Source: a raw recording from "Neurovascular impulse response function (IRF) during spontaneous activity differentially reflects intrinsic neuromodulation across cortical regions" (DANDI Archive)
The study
The authors use widefield imaging of dorsal cortex in awake, head-fixed mice to ask whether the coupling between spontaneous neuronal activity and haemodynamics depends on neuromodulators such as norepinephrine. Pupil, whisking and body movement track arousal.

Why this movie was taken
It is one of many recordings, part of a set made before and after noradrenergic receptor blockade; nobody chose it for what it shows. Male Thy1-jRGECO1a mouse Thy1_307 (metadata also list GRAB_NE, not shown), with a cannula and a window over one hemisphere, 40 to 50 min after injection. No stimulus. Left: population neuronal calcium (jRGECO1a). Right: total haemoglobin (blood volume). Both show the same field, anterior up, possibly rotated or mirrored. Each pixel's clip median is subtracted, so grey is not absolute: brighter is more, darker is less. The clip covers 54 s of a 600 s recording, about 0.3 s per frame; alternate haemoglobin frames are interpolated. Whisking is mostly at its median, but higher at about 32-40, 44-46 and 52-54 s; pupil reads 0 until about 32 s, then varies from 0 to 14% of eye diameter. Single cells are not resolved; vessel artefacts can remain; motion and bleaching were not corrected by the movie's makers. Scale not recorded.

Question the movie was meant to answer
During noradrenergic blockade, how do spontaneous cortical calcium and blood volume vary over space and time, and how do they relate to each other and to behaviour?

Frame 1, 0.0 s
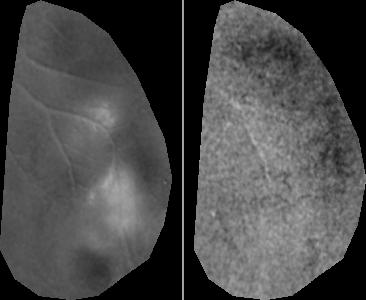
The dorsal cortex of this awake mouse is a sheet of excitatory neurons, many expressing jRGECO1a, fed by pial arteries that branch over the surface and dive into the tissue. Spiking raises neuronal calcium, and active neurons, partly through interneurons and astrocytes, normally dilate nearby arterioles, so local blood volume rises about a second or two later. Locus coeruleus norepinephrine, released with arousal, can alter both sides: it changes neuronal excitability and can constrict vessels directly. With adrenergic receptors blocked, the experiment asks how calcium and blood volume still follow each other and behaviour.

At this moment activity is regional. Calcium is above its clip median in a large posterolateral patch and a smaller one anterior to it, probably both in somatosensory cortex if the straight edge is the midline, while a small posterior area, possibly visual, sits below its median. Whisking is at its median, so no movement bout explains these patches. Total haemoglobin has no matching hotspots; it is low in anterior and lateral cortex and nearer its median elsewhere. That mismatch could simply be haemodynamic delay, and one frame cannot separate delay from weak coupling. The vessel outlines in the calcium map are probably residual absorption or motion, not neuronal signal.

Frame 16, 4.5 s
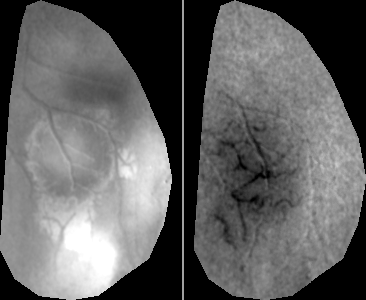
Cortical neurons pass through brief regional bursts into a strong posterior one, and blood volume appears to trail them. Lateral calcium is active at 0.6-0.9 s and falls over much of the hemisphere at 1.5 s, most deeply in a rounded central domain with a scalloped border. At 1.8-2.1 s lateral and anterolateral cortex, probably somatosensory, fires an abrupt burst of about 15-18%. Weaker lateral and posterior bursts follow, the centre recovers by 4.2 s, and at 4.5 s posterior, possibly visual, and lateral cortex fire strongly, with whisking at its median. Synchronised cortical input, perhaps thalamocortical, could drive this without movement.

Total haemoglobin drains from central cortex until about 3 s, most sharply along branching pial vessels, probably as arterioles narrow. Those vessels were already darkening at 0.6-1.5 s, so earlier activity or upstream vascular tone must contribute. Lateral and anterior blood volume climbs above its median by 3.6 s, about 1.5-1.8 s after the burst there, while the quieter centre stays drained. This favours delayed, local coupling. The posterior burst has no haemoglobin response yet. The domain's fixed border may be cortical columns or an optical effect.

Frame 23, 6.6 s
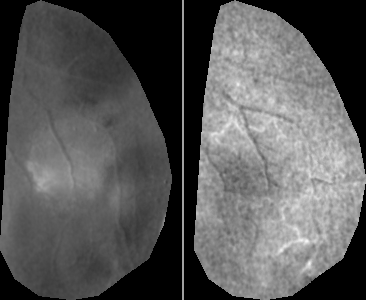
Cortical networks pass through a run of brief regional bursts, and blood volume now rises about where the first one occurred. The posterior calcium burst fades by 5.1 s, activity appears along the anterior edge of the rounded domain, and posterior cortex reactivates weakly. A strong lateral burst, probably somatosensory, is under way by 5.7 s, peaks at about 21% at 6.0 s and collapses within 0.6 s. At 6.3 s calcium fills and outlines the domain, before falling almost everywhere by 6.6 s and leaving a small patch at its posteromedial edge. Frames 0.3 s apart cannot tell spread from separate bursts, and whisking stays at its median.

Total haemoglobin refills the central trough and climbs along fine posterolateral vessels from about 6.0 s, probably arterioles dilating 1.5-2 s after the posterior burst. This supports delayed coupling despite blockade, although the broad refilling may reflect global tone. The scalloped border recurs with different bursts, and its vessels keep brightening beside flattened tissue, so a limit in the recorded fluorescence now seems likelier than columns. The lateral burst has yet to show its distinct vascular response.

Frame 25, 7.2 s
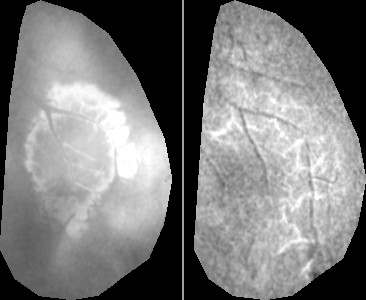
Cortical excitatory neurons recruit one another from regional quiet into the most widespread burst so far, within about 0.6 s. The posteromedial patch switches off by 6.9 s as calcium rises laterally, probably in somatosensory cortex, with fainter anterior activity. By 7.2 s calcium is high laterally, around the domain's anterior and lateral rim, and more diffusely in anterior, possibly motor, cortex. Sensory and motor areas are reciprocally connected and often co-activate, but shared thalamic drive could do the same. Whisking stays at its median, so movement is not needed. The domain's interior rises less than its rim, which may be a limit in the recorded fluorescence rather than weaker neuronal firing.

Total haemoglobin now climbs along fine branching lateral vessels, about 1 s after the 6.0 s lateral burst and too early to answer this one. This is probably the awaited arteriolar dilation, added to a rise already under way, so local coupling seems to persist under blockade. The large straight vessels look dark mainly because the tissue around them fills more; their paired light and dark edges come from slight motion.

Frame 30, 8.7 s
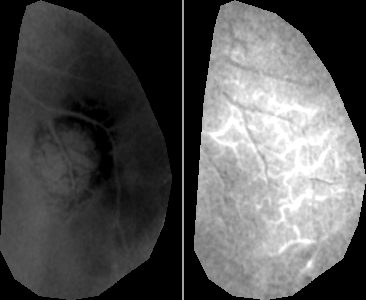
Cortical excitatory networks pass from sequential regional bursts into near hemisphere-wide quiet, while blood volume is still climbing. Lateral calcium collapses by 7.5 s as the central domain stays active, a posterior, possibly visual, burst flares at 7.8 s, and anterior and lateral activity returns at 8.1 s. By 8.7 s calcium is below its median almost everywhere. This resembles the synchronous OFF periods that cortical neurons enter between bursts in non-REM sleep (PMC7259746), probably from shared withdrawal of recurrent and thalamic drive. Whisking stays at its median and the pupil reads zero, so a drowsy or sleep-like state is plausible; blocked noradrenergic action may favour it, though this clip alone cannot show that.

The fall is deepest laterally and along the domain's anterolateral rim, where the preceding bursts were strongest.

Total haemoglobin rises widely, most along fine lateral and anteromedial branches, about 1.2-1.5 s after the 7.2 s burst. Dilating arterioles are probably answering several summed bursts, so coupling persists as a delay even as the two signals now oppose each other. Extra haemoglobin absorption may deepen the calcium fall, but its abruptness favours neuronal silence.

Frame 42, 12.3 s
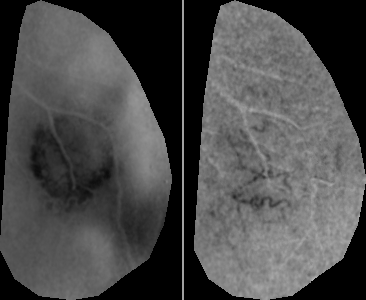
Cortical excitatory networks stay quiet for about 3 s, then reactivate region by region, while blood volume drains away behind them. Lateral, probably somatosensory, calcium lies near its floor from about 9.9 s, and posterolateral cortex is lowest at 10.8 s. The whole hemisphere is most silent at 11.4 s, when the central domain falls deepest. Activity returns along the anterolateral edge by 11.7 s, and weakly in lateral, anterior and posterior cortex by 12.3 s, with whisking at its median. The central domain and posterolateral cortex remain low, so silence ends locally. It outlasts a typical sub-second down state, suggesting a slower excitability swing, and persists after haemoglobin nears its median, arguing against blood absorption as its main cause.

Total haemoglobin peaks at about 8.4-9.6 s, then falls, until tortuous central vessels, probably arterioles, drop below median by 11.7-12.3 s. That trails neuronal silence by a few seconds, so coupling appears to work downward too. The large straight vessels, probably veins, lose haemoglobin as well but by less, so they turn from dark to bright only relative to the emptying tissue around them.

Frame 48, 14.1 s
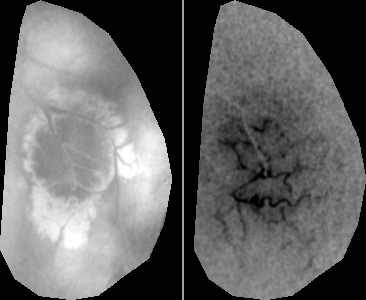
Cortical excitatory networks climb out of quiet through brief regional bursts that end in near hemisphere-wide activation, while the arterioles are still narrowing. The tentative reactivation fails, with calcium falling again by 12.6-12.9 s. A broad anterior and lateral burst, probably in somatosensory and motor cortex, appears at 13.2 s and shrinks to an anterolateral focus at 13.5 s. Lateral cortex and a patch posteromedial to the domain are active at 13.8 s, and by 14.1 s calcium is high almost everywhere, most strongly there and laterally. Successive local bursts may recruit one another, or share thalamic drive; whisking stays at its median.

The domain's interior rises less than its rim, although it fell as far or further during the silence. An upper limit on the recorded fluorescence would do this, so the interior need not be less active.

Total haemoglobin keeps draining from the tortuous central vessels and their branches, near its lowest at 14.1 s, while anterior and lateral tissue has stopped falling. The central loss probably reflects slow constriction after the long silence, which brief bursts have not reversed, although intrinsic vasomotion could contribute. If coupling holds, blood volume should rise within 1-2 s.

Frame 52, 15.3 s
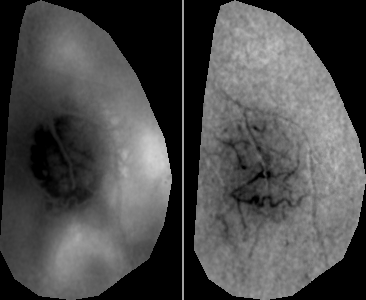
Posterior and anterolateral cortical networks now trade activity back and forth, while blood volume begins the predicted recovery. After the near-global burst, calcium collapses anterolaterally by 14.4 s but persists in posterior, possibly visual, cortex. At 14.7 s the pattern reverses, with lateral and anterior cortex active and posterior cortex quiet; posterior cortex fires again at 15.0 s. By 15.3 s its centre dims inside a brighter arc as lateral cortex reactivates, perhaps an outward-moving wave or simply a centre that quiets first. Loosely coupled thalamocortical drives could produce this alternation, though the sampling may miss faster cycles. Whisking stays at its median.

The central domain's interior now falls most, deepest medially, so its neurons clearly report silence even where its bursts look flattened.

Total haemoglobin rises in anterior and lateral tissue by 15.0-15.3 s, about 1 s after the near-global burst and 2 s after the anterior and lateral one, supporting coupling under blockade. The tortuous central arterioles remain low and only begin to refill, in keeping with the weaker and later activity at the centre.

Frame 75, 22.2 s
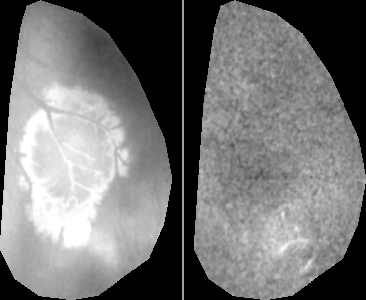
Cortical networks fire a series of brief bursts, mostly posterior, before strong activity reaches central cortex, while blood volume responds locally behind them. Nearly the whole hemisphere is active at 15.6 s and silent at 16.2 s. Posterior, possibly visual, neurons then fire at about 20% at 16.5-16.8 s, again at 17.7 s and again at 19.5-19.8 s, with most cortex quiet at 18.6 s and lateral cortex low in the last of these. Calcium recovers along the domain's rim at 21.0 s, and after a pause at 21.6 s activity is widespread at 21.9 s. By 22.2 s the domain, its rim and the adjoining posterior cortex are strongly active while anterolateral cortex is low again. Whisking remains at its median, so recurrent or thalamocortical drive probably sustains this repeated ON-OFF pattern.

Total haemoglobin rises in posterolateral vessels from about 16.2 s, is pronounced by 17.4 s and persists to 22.2 s, as arterioles summing repeated bursts would. The tortuous central arterioles refill to their median by about 16.5 s, some 2 s after the near-global burst, but central tissue then stays near its median. Recovery is thus regional under blockade. The central burst has no matching vascular rise yet.

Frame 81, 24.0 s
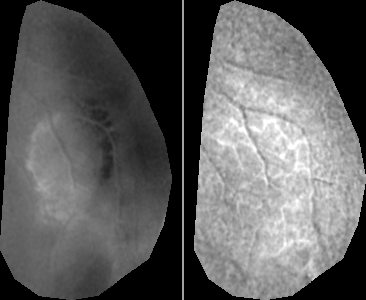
Central and posterior cortical networks alternate within fractions of a second, while arterioles answer the 22.2 s central burst. Posterior neurons fall silent by 22.5 s as central calcium begins to fade. They fire again at 22.8-23.1 s in a sharply bounded wedge, joined by lateral cortex as the centre goes quiet. Activity flips back to the central domain at 23.4 s, includes posterior cortex at 23.7 s, then collapses nearly everywhere by 24.0 s, lingering medially. The wedge lies about where visual cortex would, so area-specific thalamocortical drive is plausible; whisking stays at its median.

Total haemoglobin begins rising along the central and anteromedial branches at about 22.8-23.4 s and is widely high by 24.0 s, most of all in the formerly drained centre. This 1-2 s lag supports arteriolar dilation and preserved coupling under blockade, although earlier bursts and global tone probably contribute. The large straight vessels carry edges that reverse between light and dark every second or so, which is slight, regular motion, perhaps breathing sampled slowly, rather than filling or emptying.

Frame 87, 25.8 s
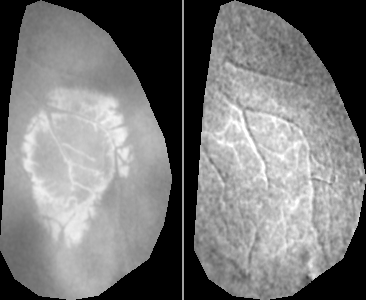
Posterior and lateral cortical networks leave quiet in alternating bursts that merge into hemisphere-wide activation. As calcium lingers weakly in the medial central domain, the posterior wedge, probably visual cortex, fires abruptly at 24.6 s. Lateral cortex joins at 24.9 s. By 25.2 s posterior cortex and the domain are silent while lateral and anterior cortex stay active; posterior cortex fires again at 25.5 s, and activity is widespread from then to 25.8 s. This resembles the 14-15 s alternation, so loosely coupled thalamocortical drives are plausible. Whisking stays at its median.

Inside the domain, thin vessels now brighten more than the tissue between them; detector saturation could flatten the brightest tissue, better explaining the rim than weak expression.

Total haemoglobin is near its plateau along the branching central arterioles, highest at about 25.2 s, 3 s after the 22.2 s central burst. Posterior blood volume was already raised and shows no separate answer to the newest burst, as expected if arterioles have been summing earlier ones. A small drop across the whole field at 25.8 s is within the sample-to-sample wobble that slight motion or pulsation produces.

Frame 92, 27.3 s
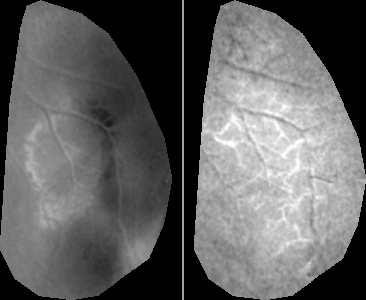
Cortical networks fire one more burst that starts anterolaterally, shifts medially, and gives way to regional quiet. Calcium falls broadly by 26.1 s, then rebounds at 26.4 s in lateral and anterior cortex, probably somatosensory and motor. By 26.7 s activity includes the domain's medial and posterior rim while the posterior wedge falls silent. Lateral calcium collapses by 27.0 s and the anterolateral rim by 27.3 s, leaving weaker medial activity and a small posterolateral patch. This could be a wave through horizontal connections or staggered thalamocortical drive; whisking stays at its median. The domain's interior stays flat beside the abruptly darkened lateral strip, consistent with saturation and making silencing inside it hard to read.

Total haemoglobin stays high along the posterolateral and central branches, where repeated bursts have held it up, so no single burst has a separable answer there. Anterior and lateral blood volume climbs to its local peak around 27.3-27.6 s, probably the arteriolar response to the strong lateral and anterior bursts of 24.9-26.7 s. Local coupling thus appears to persist under blockade, with blood volume rising as lateral neurons quiet.

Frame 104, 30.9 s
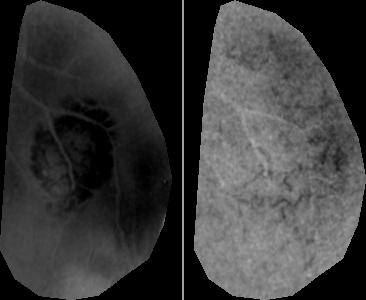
Cortical networks sink into a longer quiet, and arterioles give up their extra blood in nearly the same regional order. Calcium deepens its lateral trough by 27.9 s as medial activity fades, so silence spreads from lateral to medial cortex. Small anterolateral flickers, the clearest at 28.8-29.1 s and probably somatosensory or motor, fail to recruit the rest. At 30.9 s the whole hemisphere drops together to its lowest calcium so far, with the central domain falling last and deepest relative to its earlier level and the posterior edge least affected. Whisking remains at its median, so recurrent or thalamic drive has probably waned; falling blood volume argues against added absorption as the cause.

Total haemoglobin is near its peak until about 27.6-27.9 s, then drains. Lateral tissue drops below median by 29.4-30.0 s, roughly 2-3 s after its calcium fell, and tortuous central vessels follow by 30.6-30.9 s, probably as arterioles narrow. This supports coupling under blockade. Anterior blood volume keeps falling 1.8 s after the flicker, so such weak local activity does not reverse the decline.

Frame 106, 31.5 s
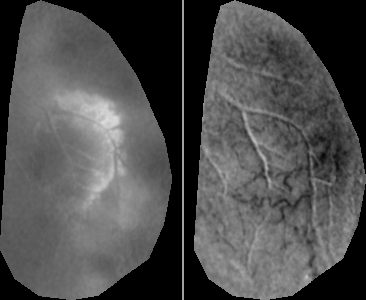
Cortical networks end their quiet abruptly, just before whisking is first recorded. By 31.2 s calcium recovers across most of the hemisphere, rising most in posterolateral cortex and along the anterolateral rim of the central domain, probably somatosensory areas, while the domain's medial side stays low. By 31.5 s posterolateral activity fades slightly, the anterior and lateral rim strengthens and the medial side recovers. This could be a lateral-to-medial wave or staggered thalamocortical drive. The burst is modest, but because whisking and pupil readings leave their floor within the next second, it may mark an arousal from a drowsy or sleep-like state; similar bursts occurred without either. Thin vessels again outshine the domain's interior, so saturation may hide its full response.

Total haemoglobin remains low laterally and is still falling along the tortuous central arterioles, as expected so soon after quiet. The paired light and dark vessel edges belong to the slight regular motion seen throughout, so they are no sign of a body movement here. If coupling holds, lateral blood volume should rise by about 32-33 s.

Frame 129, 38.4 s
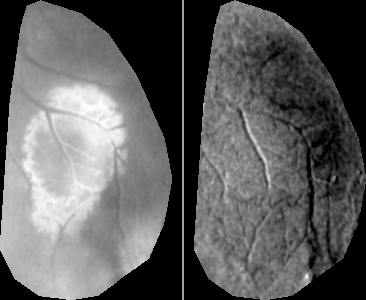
Cortical networks change rhythm as the mouse whisks: the abrupt regional flicker of the first half minute largely gives way to slower, smoother swings, and frame-to-frame calcium change falls to less than half its 13-27 s level. Central calcium stays raised from 32.4 to 34.8 s while lateral, probably somatosensory, cortex is in a trough, deepest at 33.6 s. Activity wanes by 36.0 s, then builds over about 1.5 s into central, anterior-rim and posterior cortex, peaking at 38.1 s at about 11% across the hemisphere, as large as any earlier burst, with lateral cortex little involved. Arousal input, thalamic or cholinergic, probably supports this, although flicker was also low in the preceding quiet.

Total haemoglobin gives no lateral rise after the 31.2 s burst beyond a brief flutter at 33.6 s. Anterior and lateral blood volume instead falls to its lowest of the clip at 37.8 s. Upper central branches return near their median by 36 s, but the tortuous arterioles stay low. Cortical arterioles also constrict on brief arousal from non-REM sleep in other mice (PMC9941497), so waking may withdraw a sleep-like dilation here; preceding lateral silence and vasomotion could contribute, and movement, strongest at 36-38 s, may exaggerate the minimum.

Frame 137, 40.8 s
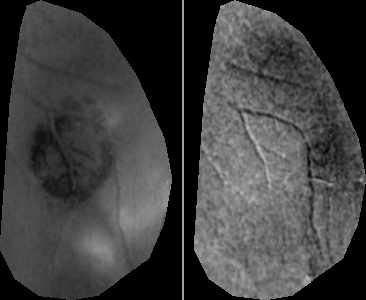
Cortical networks hand activity from central to lateral cortex as whisking ends, then drop into central quiet. Central calcium is waning by 38.7 s and near its median by 39.9 s, while lateral, probably somatosensory, neurons activate from 39.3 s, peak at 40.2 s and remain strong at 40.5 s, beyond the whisking bout. Posterior, possibly visual, cortex is silent at 39.6 s, recovers briefly, then fires in a compact patch at 40.8 s as lateral activity weakens. This again suggests loosely coupled thalamocortical drives. The central domain falls abruptly between 40.5 and 40.8 s, perhaps as arousal input ebbs, though similar silences occurred without whisking.

Total haemoglobin rises only modestly in central tissue, about to its median, although the 38.1 s activity there was among the strongest of the clip. Arterioles therefore answer weakly, or a constricting influence of the whisking period opposes them. Lateral blood volume is still well below its median but has been climbing slowly since 38.4 s, which began before lateral neurons fired and so probably reflects the ebbing of that influence at least in part. Any separate answer to the lateral activity should come in the next second or two.

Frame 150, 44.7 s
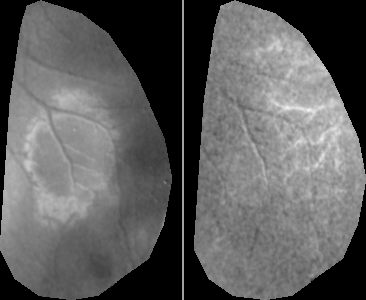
Lateral cortical networks fire the bursts that their arterioles then answer, before activity switches to central cortex as whisking resumes. Calcium is intense at 41.1-41.4 s in lateral, probably somatosensory, cortex and along the domain's anterolateral rim, breaks off across the hemisphere at 41.7 s, and returns laterally from 42.0 to 42.9 s while the centre stays quiet. The rapid flicker of the first half minute is partly back while the mouse is not whisking. Most cortex falls silent at 43.2 s, with the centre deepest, and again at 44.1 s. At 44.7 s central and medial cortex fire as lateral cortex stays low. Renewed whisking at about 44 s may bring arousal-related drive, but similar switches occurred without it.

Total haemoglobin, already recovering anteriorly and laterally, climbs steeply there from about 41.4 s, crosses its median at 42.6-43.2 s and fills fine branches by 43.8-44.7 s. This follows the lateral activity that began at 39.6 s by about 3-4 s, probably arteriolar dilation summing several bursts, on top of release from the earlier constriction. The response was therefore delayed rather than absent. The central burst awaits its vascular answer.

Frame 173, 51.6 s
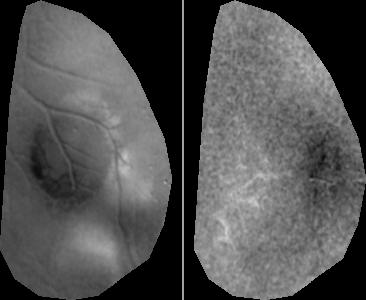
Cortical networks lose their central burst as whisking ends, and activity breaks into brief, local bursts against a long central quiet. Central calcium collapses by 45.6-45.9 s. Lateral cortex fires at 46.2 s, a rounded posterolateral patch at 47.1-47.4 s and anterolateral cortex at 48.0 s. After a deeper lateral trough, a focal anterolateral burst of about 14% fires at 49.8 s and does not recruit the rest. By 51.6 s lateral (probably somatosensory) and posterior (possibly visual) cortex reactivate, just before whisking is reported to rise; movement preparation is possible, though similar bursts occurred without it.

Total haemoglobin in anterior and lateral cortex peaks at about 45 s, completing the answer to the 40-43 s lateral bursts, then falls below its median by 48.0 s and stays low laterally. Anterolateral blood volume alone rises again, by about 0.8 uM between 49.2 and 51.6 s, so even brief focal firing can be followed by local filling. Central vessels gain only slightly by 47-48 s, 2-3 s after the central burst, and are back near their median by 51.6 s, while a medial posterior branch stays full. Coupling under blockade thus looks local, and here weak in the centre.

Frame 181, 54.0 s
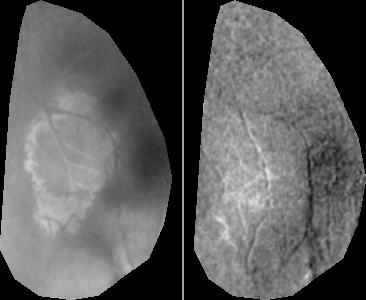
Cortical networks fall silent together, then reactivate centrally and posteriorly while lateral cortex stays quiet, this time during whisking. The lateral and posterior bursts collapse by 51.9 s, and calcium is low across the hemisphere at 52.5 s, deepest laterally and along the domain's anterolateral rim. Medial recovery is visible at 52.8 s. The central domain is strongly active by 53.1 s and peaks at 53.4 s as posterior (possibly visual) and posterolateral cortex join, and activity is easing by 54.0 s. Central firing with lateral quiet also accompanied whisking at about 34, 38 and 44.7 s, so arousal may favour it, perhaps through cholinergic or thalamic drive, but it occurred at 22.2 s without whisking.

Total haemoglobin was already high in a medial posterior branch and near its median in the centre before this burst, and the clip ends too early to show a response. Lateral blood volume remains low about 2.4 s after the brief 51.6 s activity, which was weak there. Overall, blood volume followed calcium by about 3 s in nearly every region before whisking began; afterwards only lateral cortex kept a clear delayed match. Different arousal, vasomotion and the few events left could each explain that change, so the role of norepinephrine stays open.

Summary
Excitatory neurons across dorsal cortex switch between regional bursts, near hemisphere-wide activation and quiet, while arterioles adjust local blood volume more slowly. For the first 31 s, with no whisking and the pupil at zero, calcium flickers abruptly, often within 0.3-0.6 s, in two runs of bursts (to 8.4 s and 13-27 s) separated by quiet lasting about 4 s. This resembles the ON and OFF periods of non-REM sleep (PMC7259746), though no EEG confirms sleep. Total haemoglobin integrates each run: it peaks at about 8.4-9.6 s, drains until about 14 s, fills again by 24-27.6 s and drains once more. Whisking from about 32 s brings slower, smoother calcium swings, with frame-to-frame change less than half that of 13-27 s. Anterior and lateral blood volume meanwhile sinks to its lowest of the clip at 37.8 s, even as central calcium builds to one of its largest peaks at 38.1 s. When whisking stops, lateral cortex fires from 39.6 to 42.9 s and its vessels fill by 43.8-45 s. Later activity is mostly brief and local, and central and posterior neurons fire during whisking at the end.

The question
Partly. Under blockade, calcium varies quickly by region. Before whisking, blood volume follows it in nearly every region with a lag near 3 s (2-3.3 s; hemisphere-wide correlation about 0.6), in both directions. The clearest sequences are 1.8-3.6 s (lateral burst, then filling), 7.2-9.3 s (burst, then filling), 8.7-14.1 s (quiet, then draining) and 22.2-25.2 s (central burst, then filling). After about 31 s that relation holds clearly only laterally (about 4 s); elsewhere no consistent delayed match remains, so coupling cannot be called uniform or constant. Behaviour matters: whisking goes with smoother calcium, central activity with lateral quiet, and low anterior and lateral blood volume. Haemoglobin was sampled every 0.6 s, and saturation, motion and blood absorption may distort both signals. One pre-injection clip of this mouse shows much less calcium flicker and haemoglobin following within about 0.6 s, but the animal was far more aroused and moving, so norepinephrine's own role cannot be judged.

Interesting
1. Posterior and lateral cortex alternate within about 0.3 s (14.4-15.0 and 24.6-25.5 s). Over 13-27 s, however, their activity is almost uncorrelated rather than opposed, which fits independent local slow waves better than competition. I am fairly sure of the independence, unsure of its cause or true rate. Faster imaging with EEG and thalamic recording would test it.

2. The large central activation at 38.1 s, during whisking, is followed by only a small rise in central blood volume, whereas central activity near 22-24 s was followed by strong filling. Arterioles may need several summed bursts, or arousal may weaken or oppose dilation. A brief anterolateral burst at 49.8 s was followed by local filling, so short bursts are not simply ineffective. Moderate confidence in the difference, low in the cause. Optogenetic bursts of varied duration, given in quiet and whisking states, would separate these.

3. Anterior and lateral blood volume keeps falling through the whisking bout despite adrenergic blockade. Other mice constrict cortical arterioles on brief arousal from sleep (PMC9941497), and blood volume falls back from non-REM sleep to waking (PMC7758068). If the block was complete, waking must lower blood volume partly through non-noradrenergic routes or by ending a sleep-like dilation. Low confidence: there is one long bout, draining began before it, and movement may contribute. Averaging many arousals with EEG and motion correction, before and after blockade, would test it.

